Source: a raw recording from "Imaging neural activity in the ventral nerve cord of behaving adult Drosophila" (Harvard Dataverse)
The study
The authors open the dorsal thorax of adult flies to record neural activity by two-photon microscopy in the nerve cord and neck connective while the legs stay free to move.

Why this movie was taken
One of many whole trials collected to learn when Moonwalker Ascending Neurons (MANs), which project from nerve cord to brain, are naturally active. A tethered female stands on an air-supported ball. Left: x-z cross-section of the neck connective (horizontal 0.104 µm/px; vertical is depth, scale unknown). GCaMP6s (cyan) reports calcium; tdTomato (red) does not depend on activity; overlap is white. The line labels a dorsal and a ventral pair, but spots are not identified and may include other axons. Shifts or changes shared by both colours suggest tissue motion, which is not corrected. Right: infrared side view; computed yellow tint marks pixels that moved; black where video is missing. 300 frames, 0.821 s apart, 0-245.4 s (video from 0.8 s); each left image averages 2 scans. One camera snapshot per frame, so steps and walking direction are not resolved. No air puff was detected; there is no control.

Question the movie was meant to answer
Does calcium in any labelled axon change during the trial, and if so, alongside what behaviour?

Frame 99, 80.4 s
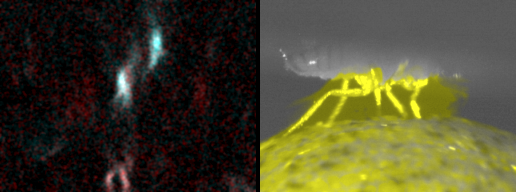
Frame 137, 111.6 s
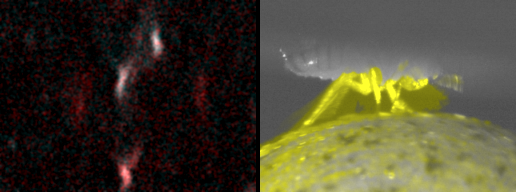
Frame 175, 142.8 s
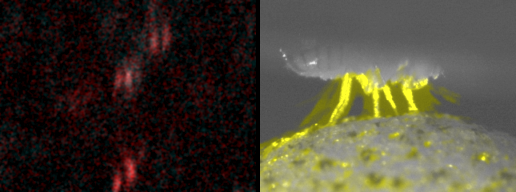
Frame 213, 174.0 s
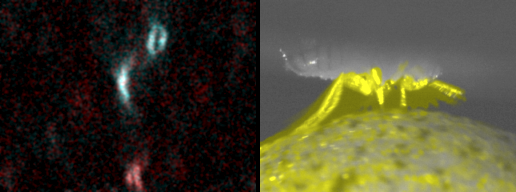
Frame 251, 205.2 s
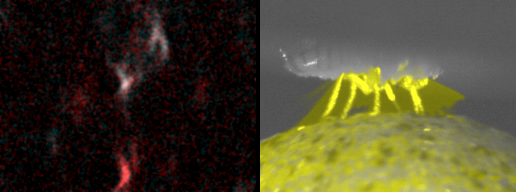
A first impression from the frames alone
Near-resting calcium in the pair while all visible legs and the ball keep moving. Seen: both axons become tdTomato-rich near 109, 126, 142, 172, 181 and 212 s although the ball turns and the legs take new positions. At 139.5-142.0 s they are almost as low as during foreleg movement on a still ball. tdTomato persists, so leaving the scan plane does not easily explain it. Inference: the axons do not simply report walking or moving; they report one kind of movement or an internal state that comes and goes within a bout.

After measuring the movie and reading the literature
Moonwalker axons can fall quiet during movement
Two nerve fibres running from a fly's nerve cord towards its brain can lose most of their calcium signal while the legs and ball keep moving (clearly in three of four recordings, from two of three flies), so movement alone does not keep them active; published work says these cells mainly signal pushing against the ball.

What cannot be tested comes first: these files hold no signed ball rotation and no full-rate video, so neither pushing nor walking direction was scored, and a stand-in based on ball height failed. The cause below is inferred. The lows are measured.

Moonwalker ascending neurons carry information from the leg-controlling nerve cord to the brain. If they simply said "I am moving", their calcium should stay up while the fly steps. In this trial it does not. I measured each axon's GCaMP against its own tdTomato. On a scale from rest (0) to active (1), the six named lows reach 0.05 to 0.28 while ball and legs move. Only the one at 141 s is truly near rest. In all, 29 of 176 continuous-movement frames are below a quarter of the range, and three other masks agree (16-19%). tdTomato falls about a tenth, so tissue motion or averaging two scans cannot produce the change. Ball movement never stopped in the five seconds before any low, though it slowed before the last.

Long lows are strong in three of four movies, from two of three flies: 126 of 201 frames in a second trial of fly 3, and 51 of 65 in fly 4. Fly 2 has 7 of 38 and mostly follows bouts, so the claim stops at flies 3 and 4.

Which movement matters? A movement map learned in one fly-3 trial predicts estimated drive in the other (r = 0.60, 0.66) and in fly 4 (0.40, 0.50), but not in fly 2, and the map from fly 4 does not reach significance for drive in fly 3. Rearward hindleg reach goes with estimated drive in four of four movies, but with calcium itself in one. Such mixed results favour a kind of movement only modestly over an internal state.

In this movie calcium also falls more slowly during movement (2.7-8.1 s) than at rest (about 2 s), so some drive probably continues through most declines. That fits weak, not absent, signalling during stepping.

The literature supplies the likely cause. The source paper links these cells' events to six-leg pushing on the ball. A 2023 survey found prominent encoding of pushing and backward walking and weaker encoding of forward walking. Individual long lows are what remains undescribed in the passages read, and those results predict them.

An abdomen-posture lead weakened on checking: a fixed patch of thorax shifted too.

Verdict: the lows are real; movement alone does not explain these axons in two of three flies; the proposed driver is untested here and already in print.

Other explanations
1) Projection, averaging or excerpting: each image averages 2 scans, which smears or doubles moving axons in both colours but cannot change their ratio several-fold; the whole trial is shown. Clipping and black level may exaggerate ratio size, not its timing. No motion correction was run. Probability 0.03.
2) Axons leaving the plane: tdTomato falls about 10% only, and lows last up to 48 s in trial 1433. 0.03.
3) Pauses missed by snapshots: the tint uses all 30 fps video frames within each frame; ball tint stayed at 36 or more for 5 s before every named low. Slowing before the 213 s low is possible. 0.04.
4) Slow calcium clearance: explains much of the slopes, not the absence of new drive. In this movie falls are faster at rest (1.9, 2.2 s) than in movement (2.7-8.1 s), so some drive probably persists during most declines; in trial 1433 they are 2.0-3.8 s moving and 3.4 s mostly still. As the whole story 0.05.
5) Internal state such as arousal, independent of limb action: not excluded; the predictor's failure on fly 2 leaves room. 0.15.
6) Speed, turning or direction: ball tint is weakly negative against drive (-0.11 to -0.32); turning and direction untested. 0.1.
7) Spots are other axons: identity untested; position and r = 0.96 match dMANs. 0.07.

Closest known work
Nearest, PMC10076225 (Chen 2023, opened by passages). Same: MAN line; prominent encoding of pushing and backward walking, weaker of forward walking, which often co-occurs with pushing. Differs: averages by classified behaviour. Left as new: only the description of individual, long lows within continuous movement, which that result predicts.
PMC6197219 (source, opened). Same: neurons, pair correlation 0.96, events tied to pushing. Differs: event-triggered averages; lows not described in the text read.
PMC11446846 (Sapkal 2024, opened by passages): ascending brake neurons for halting; other cells.
PMC7710706 (Feng 2020, abstract only, not opened): targets of the descending moonwalker neurons, not MANs.

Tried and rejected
- Ball-edge height as a pushing proxy: tracking failed (SD 7-9 px), uninformative.
- Ball tint against calcium: no useful relation.
- Foreleg reach against drive: none (-0.15 to 0.07).
- Rear reach against calcium: null in 3 of 4 movies (0.04, -0.10, 0.10); only fly 4 positive (0.40). The drive estimate assumes a 3.5 s decay.
- Common movement map for all flies: of 12 cross-movie tests on drive, 6 reach p = 0.015, the smallest possible, 6 do not.
- Abdomen posture: control patch moved too.
- Decay times as proof of no drive: in the main movie they point the other way.
- Walking direction and turning: not measurable here.

